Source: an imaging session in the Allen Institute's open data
# As a film repeats, inhibitory activity in visual cortex shifts from cells near the surface to cells below

A mouse watched a stream of different films, then one film twenty times over, then different films again. Taken together, the inhibitory neurons of its primary visual cortex barely registered the repetition: their average signal changed by less than 2%. That average hides an exchange. One set of cells, concentrated in and just below layer 1, faded from one showing to the next. Another set, mostly 170 µm deep or more, grew more active. When a new film finally appeared, the faded cells came back in about two seconds, while the mouse was standing still.

Most cells kept responding to much the same moments of the film throughout. What changed was how much each group contributed. The cells that would fade and those that would grow also behaved differently in the first half minute of the session, long before anything had been repeated.

## The circuit and the experiment

Cortical inhibition comes from several families of neurons. Parvalbumin cells inhibit the cell bodies of excitatory pyramidal neurons, and somatostatin cells inhibit their dendrites. VIP cells, common in upper layer 2/3, mainly inhibit other inhibitory cells. Layer 1, just under the brain surface, has its own inhibitory cells, including the neurogliaform cells marked by the gene Ndnf. They sit among the tips of pyramidal dendrites, where feedback from other areas arrives. A shift of activity between these families changes where on a pyramidal cell inhibition lands.

In this five-month-old male mouse, inhibitory neurons of all families made the calcium indicator jGCaMP8s. A two-photon microscope followed 555 of them, each counted once, in eight planes from roughly 52 to 288 µm deep, about 11 times a second. The families cannot be told apart in this recording, so every cell identity offered below is a guess.

The mouse was head-fixed, had no task and was free to run on a disc, which it did for 66% of the time. It saw 28 different films of about a minute each over 26 minutes, then one 81-second film 20 times in a row over 27 minutes, then 27 more films over 24 minutes. "New" here means not shown earlier in the session; what the mouse had seen on other days is unknown. The pictures themselves were not available. Times are counted from when each film reached the screen, two seconds after its logged start. Percentage changes in activity refer to fluorescence, which tracks firing but includes a steady background and is not a firing rate.

## 1. Repetition quiets cells near the surface and recruits deeper ones

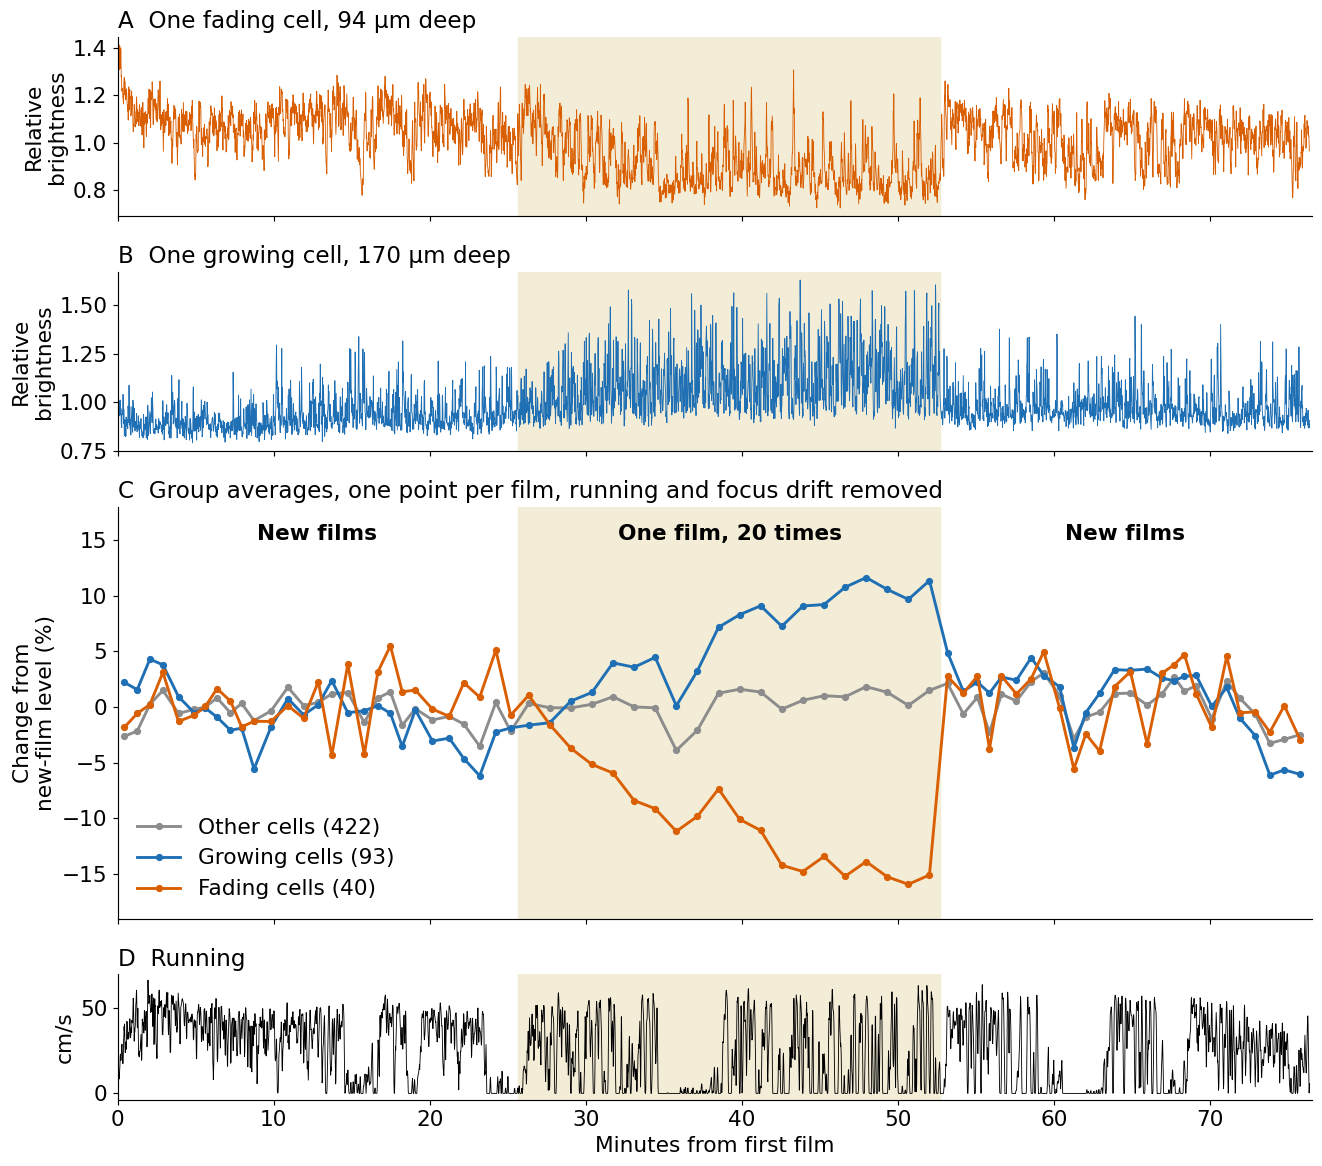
Over the first 15 showings, 40 cells (7%) declined steadily by at least 5%, and 93 cells (17%) rose by at least as much, after allowing for running and for slow drift of the microscope's focus. I call them fading and growing cells. They are the two ends of a continuum. Between the first three showings and the last five, the fading cells lost 14% and the growing cells gained 12%. The other 422 cells changed by 1%. The new films serve as the reference for drift, which is partly why they look level in panel C.

These changes are about as large as the effect of locomotion. Going from rest to running raised the fading cells by 16% and the growing cells by 10%. The fading cells had lost half of what they would lose by the sixth showing, about eight minutes in, and levelled off near the thirteenth. The growing cells kept climbing until about the sixteenth. Panels A and B show two especially clear examples. The fading cell went from being active most of the time to being mostly quiet with brief bursts, while the growing cell's bursts became taller.

The two groups lay at different depths (next figure, panel C). Fading cells made up 35% of the plane at 52 µm, 12% of the plane at 94 µm, and only 3 of the 207 cells at 224 µm and deeper. Growing cells made up 28% of those deep cells and 8% of the cells in the top two planes. Averaged over all its cells, the top plane lost 4%, while the planes at 224 and 250 µm gained 4–5%.

Other work has found similar changes over days. In layer 4 of visual cortex, somatostatin cells become more active to a familiar grating while parvalbumin cells disengage (Hayden et al., 2021). VIP cells are driven by novel images and suppressed by familiar ones (Garrett et al., 2020). In auditory cortex, layer 1 Ndnf cells respond less to a repeated sound that predicts nothing (Abs et al., 2018). My guess is that the growing cells include somatostatin cells, and that the fading cells are a mixture of layer 1 cells and upper VIP cells. This session shows opposite changes of that kind developing side by side within minutes, with no reward or task.

## 2. New films restore the fading cells and partly reverse the growth

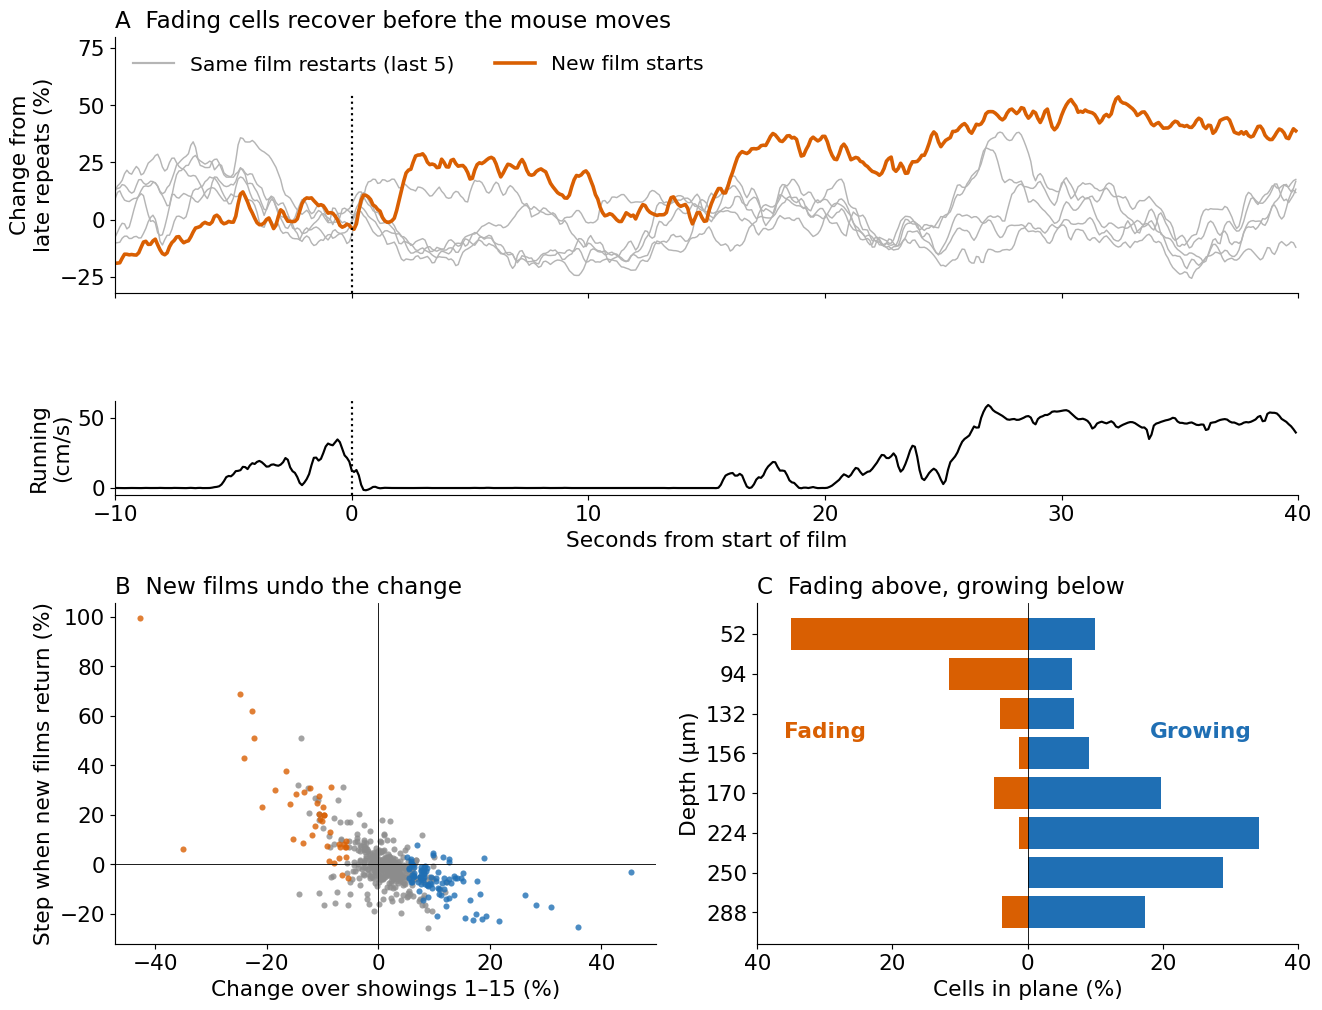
Slow trends alone would prove little, since comparable numbers of cells crept up or down during some stretches of new films. What ties these trends to repetition is their reversal when it ended. This is an independent test, because the groups were defined by the first 15 showings, and the comparison is between the last five and the eight films after them.

Across that switch, 38 of the 40 fading cells rose. The group gained 20%, which restored its earlier level. Of the 93 growing cells, 81 fell, and the group lost 7%, a little over half of its gain. Across all 555 cells, the more a cell had moved one way during the repeats, the more it stepped the other way (rank correlation −0.59, panel B). At 30 comparison points within the streams of new films, that correlation reached about −0.4 at most, and the fading group never rose by more than about 4%.

Recovery was fast (panel A). The fading cells jumped about two seconds into the first new film. The mouse had just stopped and did not move again until nearly 16 seconds in. During that pause the cells averaged 27% above their resting level in the late repeats. None of 22 other stops during the later showings left them as active. They sagged for the last five seconds of the pause, then rose further once the mouse ran. This switch happened only once, so the two seconds may reflect that particular film.

The fading cells were not simply poorly suited to the repeated film. Its first three showings drove them to within 2% of their level in the preceding films. Nor were they exhausted, since a loss built up over a quarter of an hour vanished in seconds. The likely mechanism is specific to the input. The synapses that carry this film to them may weaken with use, or the film may come to recruit inhibition onto them. A new film would bypass either one. They could also be following a signal of novelty or interest that arrives from elsewhere in the brain.

The case for the growing cells is weaker. Their fall at the switch only just exceeded their largest fall within the new films, about 6%. They were also already 2–5% more active at the start of the repeats than just before, so part of that fall may reflect a liking for this film.

## 3. Running and focus drift do not explain the exchange

The mouse ran less as the film repeated, from 78% of the time in the first three showings to 49% in the last five. But running excited both groups, so less of it should have lowered both. During fast running alone, the fading cells still lost 13% and the growing cells gained 14%. At rest alone, which was scarce early on, the figures were 17% and 8%. The fading cells' rebound was 20% during running and 22% at rest. No record of the eye was available, so a change in gaze, or a form of arousal that leaves no trace in running, remains possible.

Focus drift was substantial. About half of all cells brightened or dimmed by more than 20% over the session, and cells visible in two neighbouring planes gradually passed from one to the other. It matters most for the growing cells, which were mostly drifting into focus and ended the session about 30% brighter than they began it. Their 12% gain is what remains after about half of their apparent rise is put down to drift. The head counts are therefore soft: other reasonable allowances for drift give roughly 30 to 75 fading cells and 60 to 220 growing cells.

The drift was smooth across the switch, however, and cannot produce a sudden reversal. Both groups stepped by almost the same amounts with no allowance for it. Among the 168 cells whose brightness was stable, the reversal was about as clear as in the whole population (correlation −0.67).

The rebound also belonged to the fading cells' own bodies. Their raw light rose by 8% at the switch, while the surrounding mesh of axons and dendrites rose by 1%.

## 4. The first film foretells which cells will fade

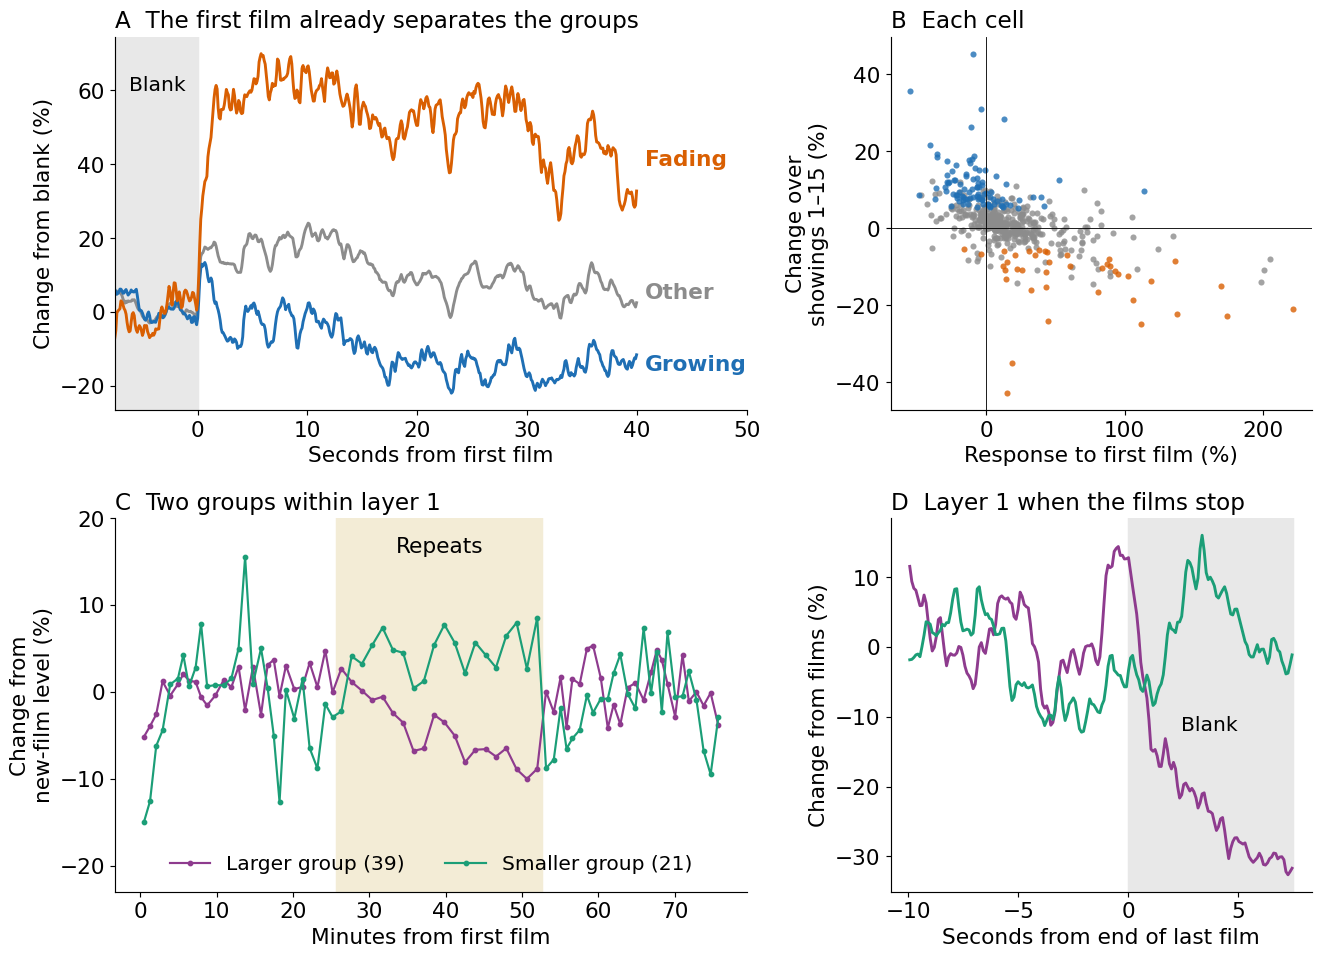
When the blank screen gave way to the very first film, the future fading cells leapt up and averaged 57% above their blank-screen level over the first half minute (panel A). Of the 40, 38 rose. The future growing cells gave a brief response and then sank, averaging 9% below their blank-screen level, and 68 of the 93 fell. The remaining cells rose by 13%. The mouse slowed from about 50 to 20 cm/s as the film began, but the growing cells stayed low after it sped up again. Settling of the focus may have added to their fall, since those that drifted least sank by 6%.

Across all cells, this opening response predicted the change during the repeats, which began 26 minutes later (rank correlation −0.59, panel B). The relation was nearly as strong after allowing for depth and drift (−0.55). Repetition thus tended to work against each cell's first reaction. Cells that the first film had excited most lost activity, and cells that it had lowered gained.

One interpretation is that the growth is partly an escape from inhibition. If the fading cells inhibit the growing cells, as VIP cells inhibit somatostatin cells, one weakening input could explain both changes. The influence could also run the other way, because somatostatin cells strongly inhibit layer 1 Ndnf cells (Abs et al., 2018).

The groups' moment-to-moment fluctuations fit either idea. With the film and running accounted for, they still rose and fell together (correlation +0.35), but far less than random sets of cells from the same depths (+0.75). With the fluctuation shared by the whole population set aside, they moved in opposition (−0.30), although opposite responses to a common input could do the same.

One result goes against a simple release. When the last film ended and the fading cells dropped by 31%, the growing cells did not rebound in the seven seconds recorded. They fell by 9%, as part of a decline that involved 89% of all cells. The opening and closing blanks were each a single short event.

## 5. Layer 1 also contains cells that do not fade

The 60 cells at 52 µm did not all behave alike. Their fluctuations during the first stream of films divided them into groups of 39 and 21. The division held in the last stream, where pairs of cells within a group correlated at about 0.22 and pairs across groups at 0.05, so the groups were nearly independent. The boundary is soft, and other ways of drawing it put from 16 to 42 cells in the second group.

The larger group contained 19 of the plane's 21 fading cells. The first film excited 36 of its 39 members, and running excited 35. When the films ended, the group dropped by about a quarter (panel D).

In the smaller group, the first film suppressed 16 of 21 cells, and running excited only 11. These cells did not fade during the repeats (panel C), and they stayed active when the screen went blank, with about half rising above their level during the films. When new films returned, 19 of the 21 fell, by 12% as a group. That fall is only suggestive, because the group swung by up to 10% at other times.

Layer 1 is known to hold more than one inhibitory type. In a study that identified cells by their genes after imaging, the Sncg class was almost always suppressed by gratings, while the Lamp5 class, which includes neurogliaform cells, contained both excited and suppressed cells (Bugeon et al., 2022). The smaller group could belong to either. Whatever their identity, neighbouring cells in layer 1 follow different rules, so that some inhibitory activity there persists when the screen is familiar or empty.

## 6. Every cell follows the film, and most keep their preferred moments

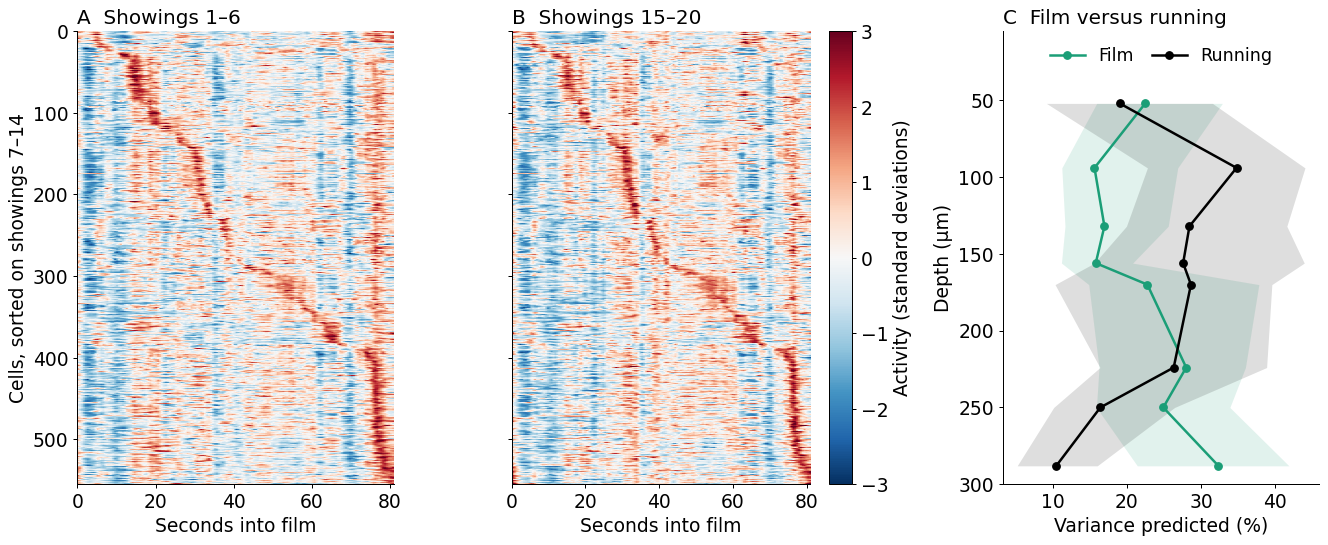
No cell was indifferent to the screen. All 555 repeated their pattern from one showing to the next more closely than chance allows. The median correlation between single showings was 0.30, against a chance limit of about 0.04. All still passed once running, the surrounding tissue's signal and the population average were accounted for. The 24 least reliable cells had about half the usual signal relative to noise, so they may simply have been harder to see. Cells too dim to detect would be missing from this count.

The cells shared some preferences, and 34% peaked in the film's last six seconds. The mouse also tended to run in that stretch, and allowing for this lowers the share to 21%. Yet the cells differed enough to be very informative. From half a second of their activity, the correct one of the film's 162 half-second moments could be identified 85% of the time in a held-out showing.

These patterns largely survived the exchange (panels A and B). A cell's response profile correlated at a median of 0.71 between sets of five showings close in time, and at 0.65 between the start and end of the repeats. Even the fading cells kept theirs (0.65 from start to end). A readout built on the first five showings identified 68% of moments in the last five, compared with 73% for one built on the five showings just before them. Repetition lowered the fading cells and raised the growing cells at nearly every moment of the film.

Cuts from one film to the next drew a brief population response that peaked after about 0.3 seconds. They reliably excited 98 cells and suppressed one. Fading cells were no more likely to respond to cuts than growing cells (15% and 19%), so they are not especially detectors of abrupt change.

A probable explanation for the stability is that each inhibitory cell pools a fixed set of excitatory inputs, which determines when it fires, while familiarity acts mostly on how strongly it fires.

## 7. Running dominates upper layer 2/3, and the film dominates deeper down

Running excited 493 cells (89%) and suppressed 15 (3%). This agrees with the finding that locomotion raises the activity of VIP, somatostatin and parvalbumin cells alike during visual stimulation (Pakan et al., 2016). Across 66 starts, the population began to rise about a third of a second before the disc moved. That timing favours an internal signal over feedback from the moving body, although shifts of posture could come earlier still. Running did not measurably shift the focus, so the rise is unlikely to be a movement artefact.

The balance between running and vision changed with depth (panel C above). At 94–156 µm, running predicted a median 30% of a cell's variance in held-out showings, and the film predicted 17%. At 288 µm the order was reversed, with 10% for running and 32% for the film. The film was the better predictor for 28% of cells in the upper band and 85% in the deepest plane. Layer 1 broke the trend, with the two about equal.

The gradient probably reflects a changing mixture of cell types. Inhibitory subtypes differ systematically in their response to arousal and in their receptors for acetylcholine, which is released in active states (Bugeon et al., 2022). Deeper cells also lie closer to the visual input arriving in layer 4.

## What this suggests about the circuit

In this one mouse, the inhibitory population carried three signals at once. The pattern across cells told which moment of the film was on the screen. The overall level followed running. The balance between a superficial group and a deeper group followed how often the film had just been seen.

If the guessed identities are right, a new scene engages layer 1 and VIP cells, and a familiar one hands control of pyramidal dendrites to somatostatin cells. The fit is imperfect, since gratings almost never suppress somatostatin cells (Bugeon et al., 2022), whereas the first film lowered most growing cells. Such a handover could dampen responses to what has already been seen while leaving the circuit ready for anything else. Pyramidal cells were not recorded, so this consequence is untested. The repeated film was also never shown again after the switch, which leaves open whether the circuit had formed a lasting memory of it or only a passing adaptation.

